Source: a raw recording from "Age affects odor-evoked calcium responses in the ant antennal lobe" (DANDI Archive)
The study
The authors image odour responses in the antennal lobe of living clonal raider ants (Ooceraea biroi) and ask whether odour coding differs between two-week-old, nurse-like workers and two-month-old, forager-like workers. Ants received five general odorants, two alarm pheromones or paraffin oil solvent; odours were at 3% or 48%.

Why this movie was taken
It is one of many recordings in that collection, not chosen for what it shows. A 61-day-old worker (clonal line B; ie1-DsRed, ObirOrco-QF2, 15xQUAS-GCaMP6s) receives 3% ethanol, a general odorant, triggered from 2.4 to 7.4 s. GCaMP6s reports calcium in Orco-positive olfactory sensory axons in the glomeruli. Right antennal lobe, two-photon; up is lateral, right is anterior, though the picture may be rotated or mirrored. Top row: mean of 4 planes 25-70 µm deep; bottom: 4 planes 85-130 µm deep. Left: fluorescence; right: dF/F against the first 3 volumes (dark grey no change, brighter a rise, black a fall). 40 volumes, 1.21 s apart, 0-47.18 s; 0.385 µm per pixel. Only 8 of 33 planes are used, so some glomeruli are missed. Planes are aligned in x and y only; depth motion and bleaching remain and can mimic changes.

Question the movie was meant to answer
Does calcium in the glomeruli of this older ant change around the ethanol stimulus, and if so, where and when?

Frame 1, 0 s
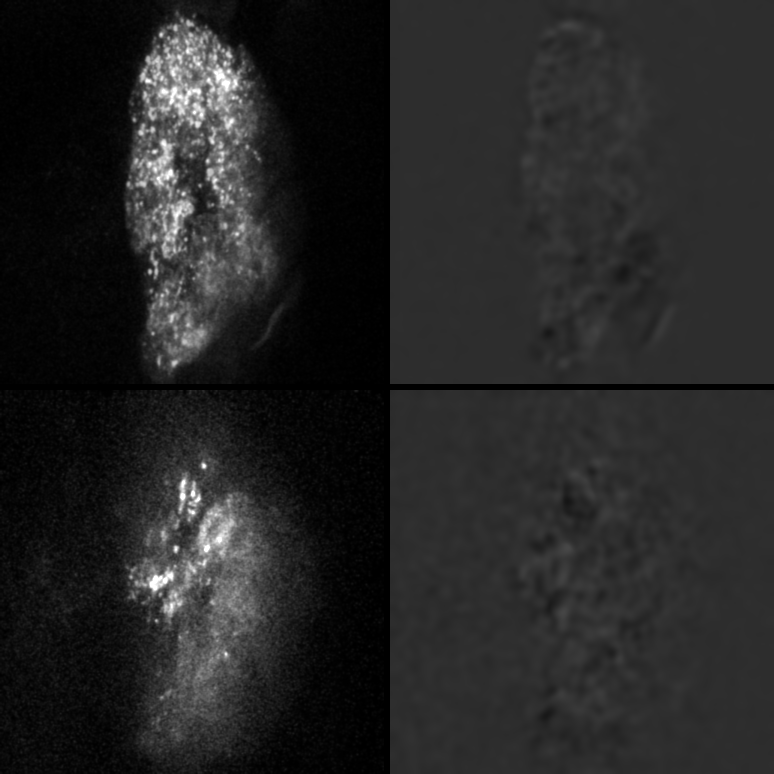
The axon terminals of Orco-positive olfactory sensory neurons fill this antennal lobe, carrying odour information from the antenna to the brain. In insects generally, neurons expressing the same receptor converge on one or a few glomeruli, where they synapse onto projection neurons and local interneurons; ants have several hundred glomeruli. When an odorant opens receptor–Orco channels on the antenna, spikes travel down the axons and open voltage-gated calcium channels in the terminals. Calcium binding then brightens GCaMP6s, so a glomerulus lighting up reports presynaptic input, not the projection neurons' output. The 3% ethanol pulse will test which receptor channels, if any, this forager-aged worker engages.

At present the lobe is unstimulated. GCaMP6s already outlines densely packed, punctate terminals around a darker core in the shallower planes, probably neuropil poor in labelled axons. Deeper, scattered bright clusters and one rounded profile, probably a glomerulus with labelled terminals concentrated toward its rim, stand out from haze, partly because tissue scatters light. This resting brightness mixes sensor abundance with resting calcium, so it does not rank glomeruli by activity. The dF/F is nearly flat, with no glomerulus-shaped rise; since this volume belongs to its own baseline, that is expected and cannot prove silence. The faint paired light and dark edges probably reflect slight tissue motion.

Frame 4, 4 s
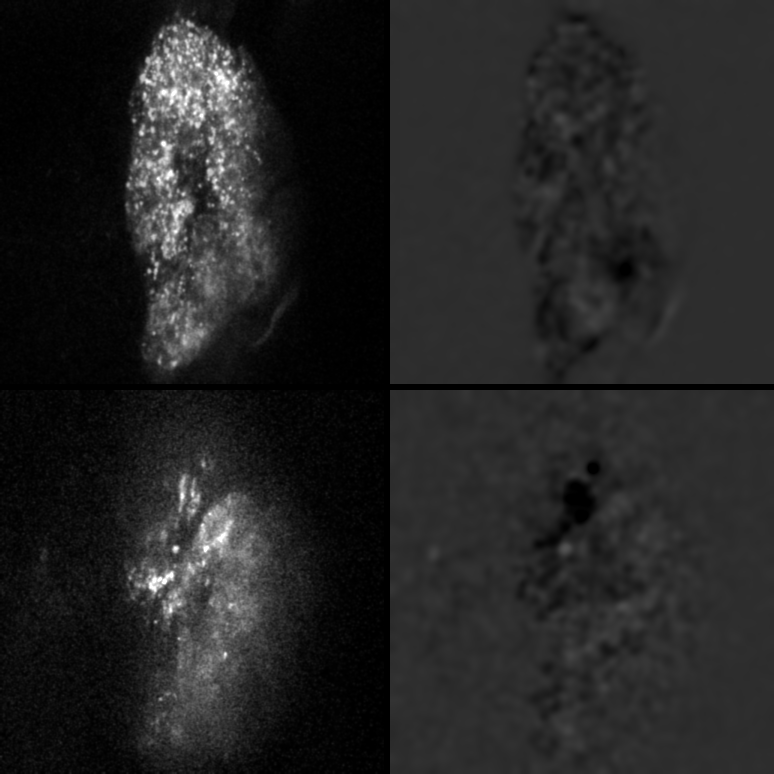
About a second after the ethanol trigger, no receptor channel shows a convincing calcium rise; the lobe instead seems to have moved. The main change is a loss: the deep cluster of bright terminals toward one end dims by about a fifth and smears within one volume, and a smaller patch of shallow neuropil also falls.

Odour can lower terminal calcium by suppressing spontaneous sensory firing or, in Drosophila, through GABA receptors on the sensory terminals (PMC4994068). A fall of this size in a second would not be too fast for GCaMP6s, so speed alone cannot exclude that. Shape can argue against it: an isolated punctum beyond the cluster loses about half its peak and shifts by roughly a micrometre, part of the cluster blurs away, and a faint spot appears outside the lobe. The tissue has therefore probably shifted, partly in depth, carrying the cluster out of the sampled planes. The ant may have moved in response to the odour or airflow, but one volume cannot show that.

Weak rises beside the cluster and near the lobe's narrow end lack clear glomerular outlines. Whether they persist will help separate response from motion.

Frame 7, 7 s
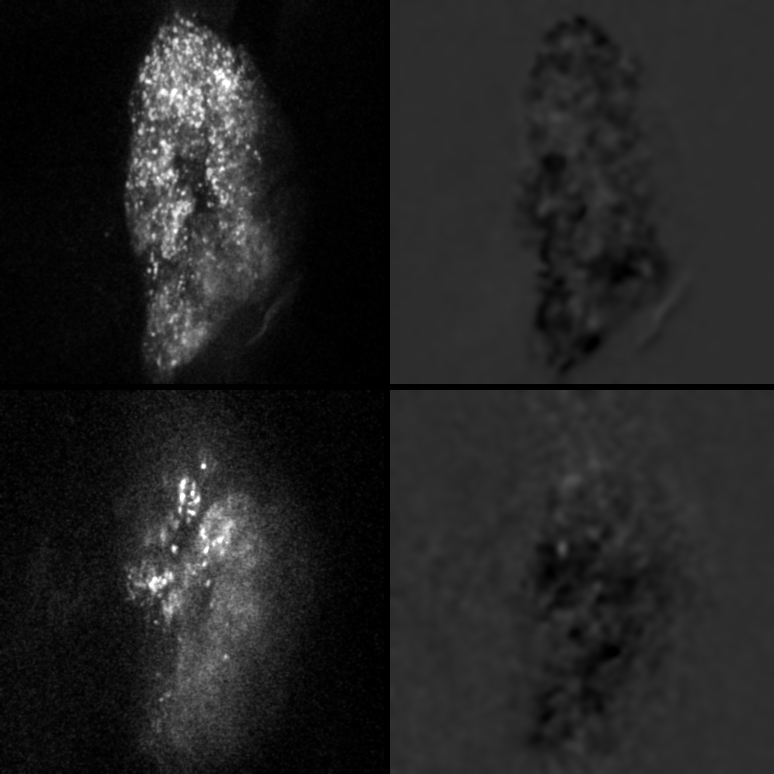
Nearly five seconds after the ethanol trigger, still no receptor channel shows a lasting, glomerulus-shaped calcium rise. The deep terminal cluster that collapsed at 4 s regained only about half its loss in the next volume, stayed some 10% down at 6 s, and reached baseline only now, its puncta crisp again. The isolated punctum beyond it had recovered most of its loss already at 5 s. Recovery over a few seconds, with ethanol still on, could be calcium or movement; the return of sharpness favours a depth shift. Of the weak rises noted earlier, the one near the narrow end is gone, while a spot beside the cluster faded and is back at about 20%, but it is only punctum-sized.

A slower change has followed: GCaMP6s signal falls patchily through the middle of the deep neuropil and along parts of the shallow lobe, growing from 5 to 7 s. Reduced spontaneous firing or presynaptic inhibition could lower calcium across many terminals. But the losses follow edges and mottled patches rather than glomeruli, while the deep puncta change sharpness, so the lobe has probably settled at a slightly different depth, perhaps with some bleaching. Recovery after odour offset would leave inhibition possible; bleaching should not reverse.

Ethanol at 3% may simply drive these Orco neurons too weakly, or engage glomeruli between the sampled planes.

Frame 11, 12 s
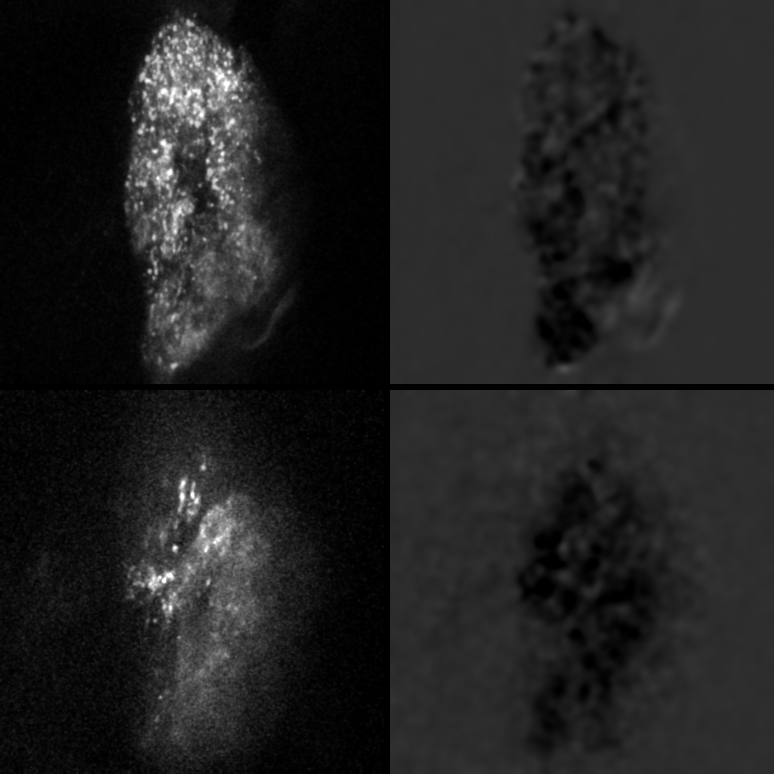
Ethanol has been off for nearly five seconds, and the labelled sensory terminals have not returned to baseline. GCaMP6s signal falls further, most steeply at the narrow end of the shallow lobe from 10 to 11 s, and over more of the deep neuropil. If ethanol had suppressed firing or recruited presynaptic inhibition, calcium would probably be recovering by now, though lingering odour or slow inhibition could delay it.

Tissue movement explains part of this. The deep terminal cluster fell to about 10% below baseline at 8 s, halved that deficit by 10–11 s, and dips again by about 16% at 12 s, when the isolated punctum beyond it also loses roughly a third of its peak. A thin rise rims the shallow lobe's tip in the same volume, and a curved strand outside the neuropil, perhaps sheath or trachea, brightens and changes shape. The deep neuropil, by contrast, levels off from 8 to 11 s and then drops further without recovering, so bleaching or slow drift may add to its loss.

No receptor channel shows a clear off-response. One tiny deep spot brightens and fades repeatedly among the losses, but it is too small and unsteady to be a glomerulus responding.

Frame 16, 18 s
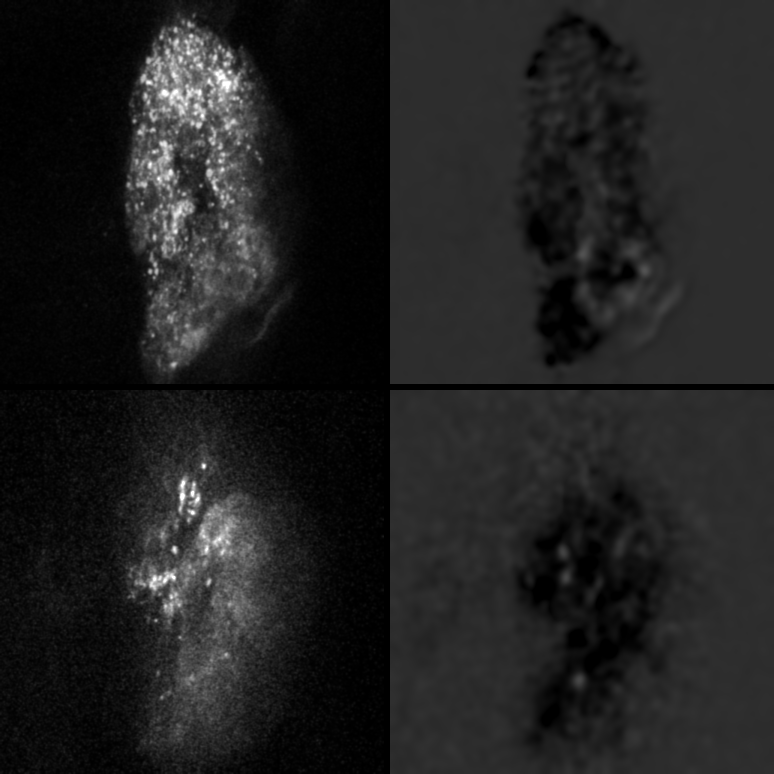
More than ten seconds after ethanol ended, the sensory terminals still show no convincing delayed response, and the lobe keeps moving. The deep terminal cluster goes dark again at 15–16 s, by about a quarter, with the same blurring and loss of its inner puncta as at 4 s, then returns to within about 5% of baseline by 17 s while the neuropil beside it falls. This deeper collapse, with no odour pulse, weakens any link between the first one and ethanol. Neighbouring regions trading brightness within a volume suggests the brain is rocking or tilting, perhaps from the ant's own body or muscle movement.

At 18 s a weak, partial ring rises near the narrow end of the shallow lobe. It could be the rim of a glomerulus, but the strand outside the neuropil brightens with it, so refocusing is likelier than calcium entry. Deep bright specks are similarly punctum-sized.

The narrow end itself stays dim throughout. Lasting tissue displacement, probably with some bleaching, fits best; prolonged inhibition there cannot be excluded.

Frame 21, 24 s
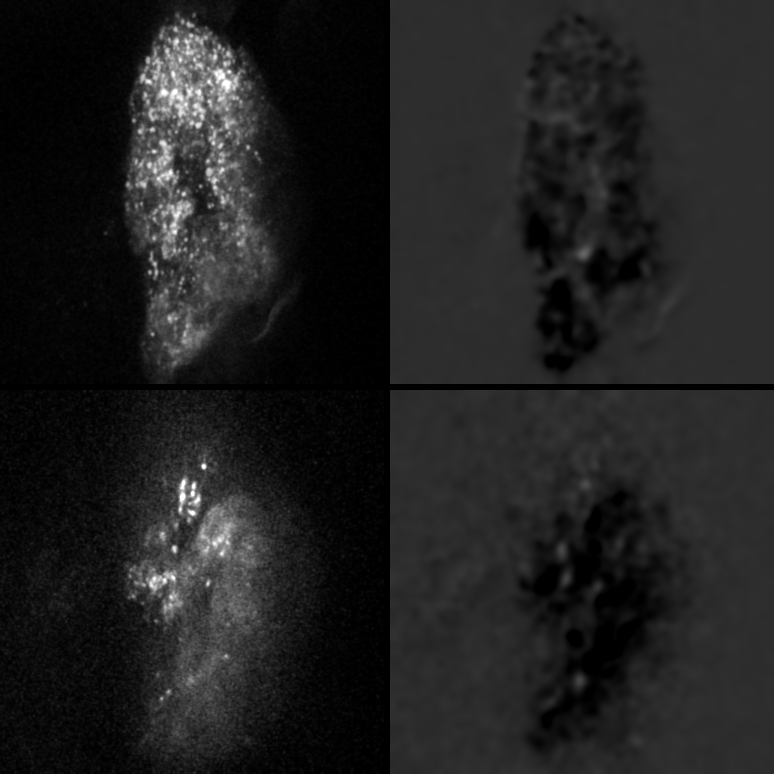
Some seventeen seconds after ethanol ended, the sensory terminals show no delayed calcium response, and the brain is still rocking. The deep terminal cluster dips again at 19 s, by about 16% and so more weakly than at 15–16 s, recovers by 22 s and ends close to baseline while the neuropil beside it darkens to about 23% below. Such repeated dips without odour look like body or muscle movement rather than an olfactory signal.

The partial ring seen at 18 s has faded and dark patches now occupy part of its place. It weakened and returned together with the strand outside the neuropil at 19 and 21 s, which supports refocusing over a glomerulus filling with calcium.

One small spot where the narrow end joins the shallow lobe persists and is brightest at 24 s. It could be a few spontaneously active terminals, but it sits between shifting losses, so displaced bright puncta are likelier. The narrow end stays dim, leaving lasting displacement plus some bleaching as the best explanation.

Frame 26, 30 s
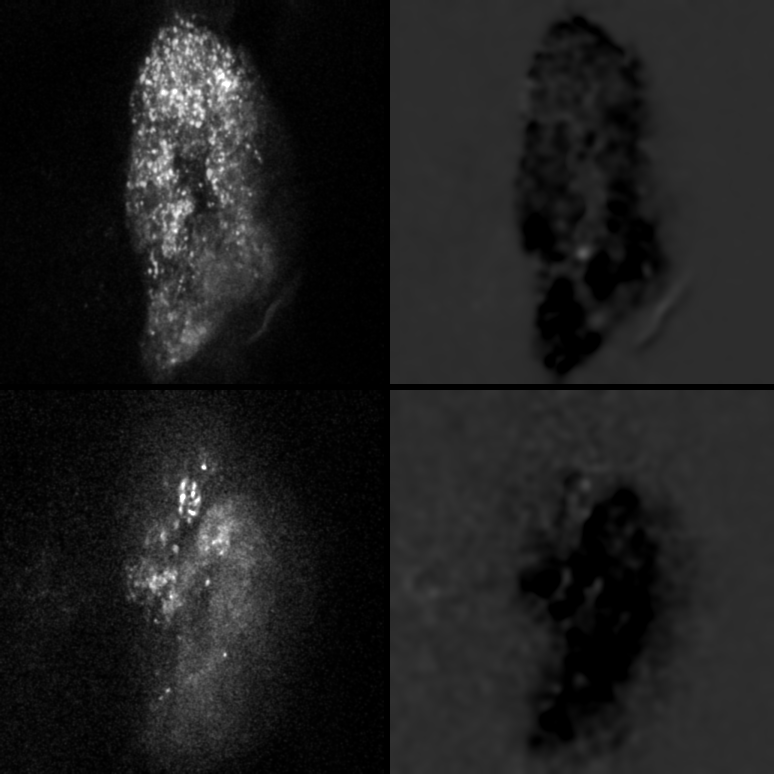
About 23 s after ethanol ended, the sensory terminals still show no glomerular calcium rise; their GCaMP6s signal is instead sinking more widely. Between 24 and 30 s the losses in the deep neuropil merge into an almost continuous dark area, and the narrow end, the flanks and the far tip of the shallow lobe fall too. The spread is fairly gradual, unlike the earlier one-volume collapses, so bleaching or slow depth drift probably now contributes more than rocking. Bleaching alone does not fit, because the deep terminal cluster stays crisp and near baseline beside the darkening neuropil. A slow fall in resting calcium cannot be excluded, but it has no clear link to the odour.

Brief movement continues: at 27 s small spots rise near the narrow end, then are mostly gone by 28 s, too quick and punctate for a glomerular response. The small spot at the junction dims only slightly by 30 s and stays well above its baseline. It is the size of a single bouton, so it could be one persistently active terminal, but a punctum carried into focus and left there is likelier. The strand outside the neuropil also remains visible above baseline, though unsteadily, which fits a displacement that has not reversed.

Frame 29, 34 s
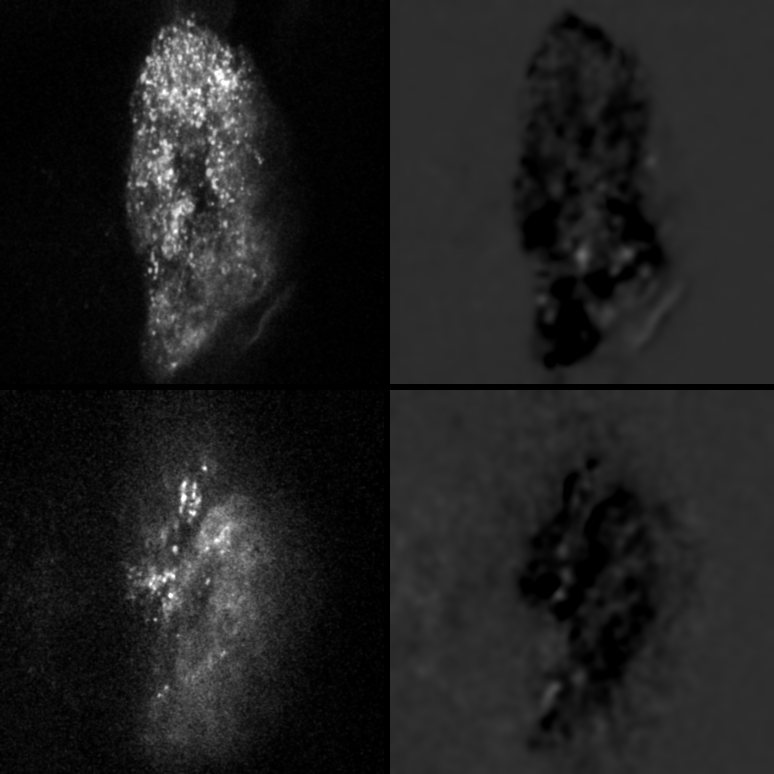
About 27 s after ethanol ended, the sensory terminals still show no response that can be tied to the odour, and the brain is rocking again. The most glomerulus-like event so far comes at 33 s, when the deep terminal cluster rises as a compact ring, along with the isolated punctum beyond it. By 34 s both have fallen to about 16% below baseline. A short burst of firing could brighten GCaMP6s, but would not by itself carry the signal so far below its earlier level, and the strand outside the neuropil fades at 33 s and returns at 34 s, opposite to the cluster. Tissue moving through focus explains both better than a spontaneous burst in these axons.

The nearly continuous deep loss breaks into patches by 31 s and stays shallower through 34 s, when the deep neuropil is about 19% below baseline rather than the 29% of 30 s. Bleaching would not reverse like this, so depth drift probably caused much of that spread. The narrow end stays largely dim. The small spot where it joins the lobe remains, about as bright as at any time, which fits a punctum held in a shifted focus but could also be a single active terminal.

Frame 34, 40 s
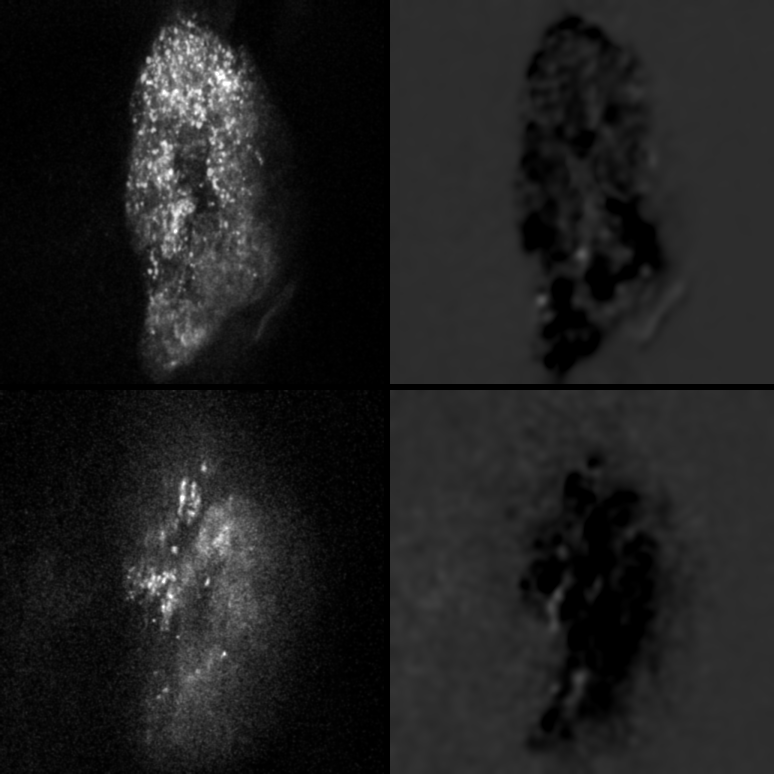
About 33 s after ethanol ended, the sensory terminals still show no glomerular calcium rise, and GCaMP6s signal is sinking again in the deep neuropil. Loss there spreads from 36 s and is nearly continuous by 40 s, undoing the partial recovery at 31–34 s.

The deep terminal cluster, already down at 34 s, darkens further at 36–38 s to about 30% below baseline, and the isolated punctum beyond it loses half its peak. By 40 s the cluster has regained some signal, to about 21% below, while the neuropil beside it has gone on falling. Neighbours moving in opposite directions fit a tilt or depth shift better than bleaching, which should dim both steadily; a slow fall in resting calcium remains possible in the neuropil.

Movement shows elsewhere too. The strand outside the neuropil blurs at 35 s, almost vanishes at 38 s and returns by 39 s. It faded as the cluster rose at 33 s but faded with it at 38 s, so the brain probably shifts in more than one direction. The shallow narrow end eases to about 23% below baseline at 36–38 s and then sinks to 28% by 40 s, so its loss is not a steady decline either.

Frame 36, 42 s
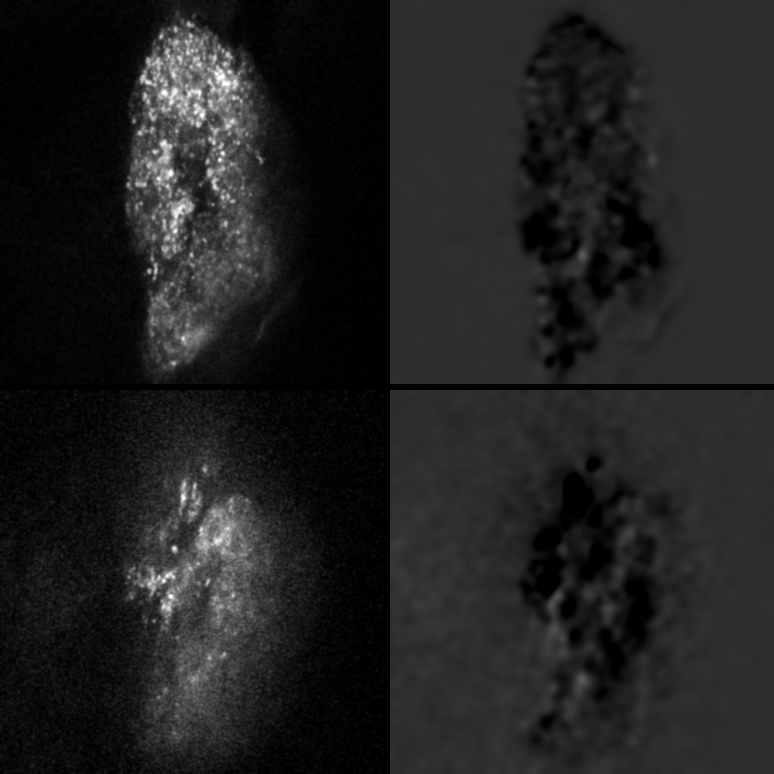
About 35 s after ethanol ended, the sensory terminals still show no odour-linked rise, and the brain has shifted again. At 41 s the bright deep terminal cluster and the isolated punctum beyond it sink and blur, while the neuropil beside them stays almost continuously dark. By 42 s much of that neuropil returns toward baseline, from about 25% to 16% below, but the cluster stays low, nearly 30% down. Neighbours changing in different volumes and directions fit tissue tilting or sliding through the sampled depths. The strand outside the neuropil is faint at 42 s, supporting this.

The rounded, glomerulus-like profile beside the cluster becomes clearer, but its signal only recovers toward baseline, so refocusing is likelier than calcium entry. A rebound in spontaneous firing could also brighten these axons, but would not explain the cluster's blurring.

Because bleaching cannot reverse, it can account for only part of the deep loss. In the shallow lobe, the narrow end recovers sharply within one volume, from about 27% to 17% below baseline, again as refocusing would give, though a loss persists.

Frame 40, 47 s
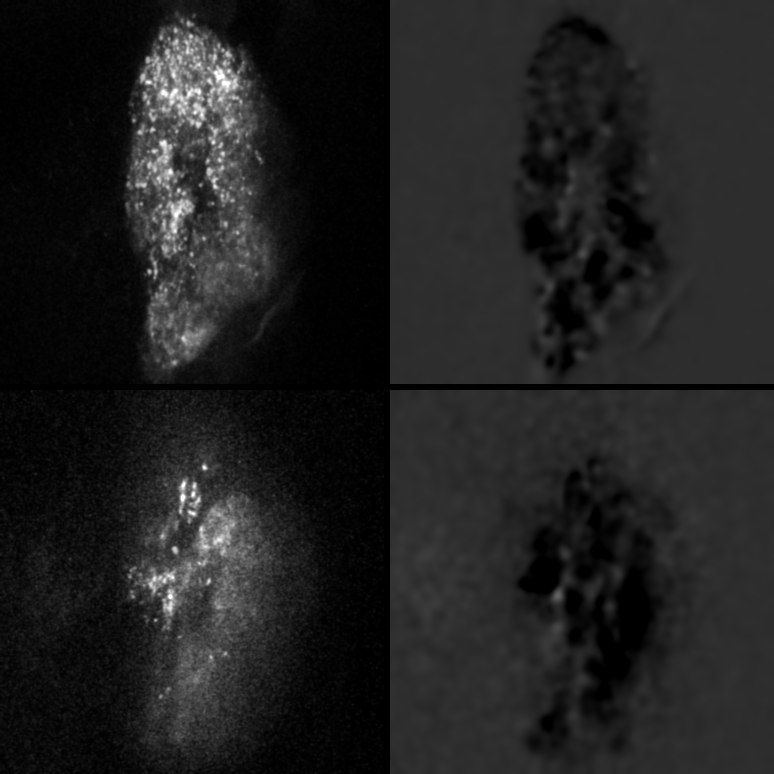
The recording ends about 40 s after ethanol stopped, with the sensory terminals showing no calcium rise that can be tied to the odour and the brain still rocking. The deep terminal cluster recovers only halfway at 44 s, to about 15% below baseline, sinks again to 25% below by 46 s, then sharpens and partly recovers by 47 s while the deep neuropil beside it darkens. At 44 s a weak, patchy rise spreads along the deep neuropil away from the cluster. It has mostly gone one volume later, leaving one punctum-sized spot that stays bright, and outlines no glomerulus. Sharpening puncta and neighbours changing in opposite directions fit tilting tissue better than calcium.

The narrow end of the shallow lobe also recovers strongly at 44–45 s, to about 9% below baseline, and ends some 14% below. Bleaching there can be no larger than that smallest deficit, unless a rise hid more, so most of its earlier loss was probably displacement.

Overall, this forager-aged worker shows no detectable response to 3% ethanol here. Weak responses masked by movement, glomeruli between the sampled planes, or neurons without Orco, which are unlabelled, could still have been missed, so the trial does not show that its antennae ignore ethanol.

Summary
Orco-positive sensory neurons carry odour signals from the antenna to glomeruli, where their terminals contact projection neurons and local interneurons. Odour-driven spikes let calcium into these terminals and brighten GCaMP6s, so this movie reports sensory input to the lobe, not its output. The unstimulated lobe at 0 s shows dense shallow puncta, sparser deep clusters and one rounded deep profile, probably a glomerulus. During ethanol (2.4–7.4 s), no sampled glomerulus shows a lasting rise. Instead, one deep terminal cluster dims by about a fifth at 4 s and regains baseline by 7 s; similar dips at 12, 15–16, 19, 36–38 and 41–42 s, without odour, point to brain movement. Signal falls across both depths by 12 s, then deepens and eases unevenly, with deep loss most continuous near 30 and 39–41 s. Partial recoveries at 31–34, 42 and 44 s argue against bleaching alone. A compact ring at 33 s vanishes within one volume. One bouton-sized spot in the shallow lobe brightens from about 13–16 s and stays bright to the end, too small for a glomerulus. By 47 s, the deep neuropil is still about 20% down and the narrow shallow end about 14%, after a near-recovery at 44–45 s. Displacement, probably with modest bleaching, explains most of this, although some fall in resting calcium remains possible.

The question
The movie answers partly. I saw no calcium rise attributable to ethanol: during the pulse and the next five seconds, no glomerulus-sized patch of the lobe rises more than about 7%, and no rise is sustained. In another ant of the same age, 48% 3-hexanone raises deep glomeruli by 80–90% for many seconds, so a strong response would be seen. A second 3% ethanol trial in the same ant also gives no sustained glomerular rise. The main change is a fall, spreading from about 5 s through the deep neuropil and the narrow shallow end. Its patchy edges, reversals and changing puncta favour motion, and the repeat trial shows neither the cluster's collapse at 4 s nor such a deep neuropil loss, but suppression cannot be excluded. The candidate rises at 18 and 33 s come long after odour offset and accompany refocusing. A low dose, moving tissue, unsampled planes and unlabelled Orco-negative neurons mean this cannot establish that the older ant is unresponsive, nor reveal any effect of age.

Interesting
First, the brain shifts repeatedly, first about 1.2 s after ethanol onset. Feeding muscles, haemolymph pulses or body movement could drive this. I am fairly confident of movement, because the cluster takes on the same blurred look at 4, 15–16 and 41–42 s and an isolated punctum shifts and loses half its peak, but not of its cause or any link to odour. Fast imaging with body video, an inert fluorophore and solvent trials would test it.

Second, the deep terminals include coarse, bright puncta in rows, unlike the fine shallow speckle. They could be large boutons, axon bundles or, in an old ant, autofluorescent granules. The contrast is clear, its identity uncertain. Spectral imaging of GCaMP-negative siblings, synaptic staining and single-axon tracing would distinguish these.

Third, loss differs by region in its time course: a deep cluster at the lobe's edge falls by about 20% by 18 s and stays there, while the other deep cluster and the narrow shallow end swing widely and end about 15% down. The edge cluster also dims by a similar amount in the same ant's repeat ethanol trial and, for a time, in its alarm-pheromone trial, so this is not specific to ethanol. Bleaching of bright terminals, slow drift or falling spontaneous firing could each contribute; my confidence is low. Full three-dimensional registration, no-odour recordings and GABA-receptor blockers would test this.

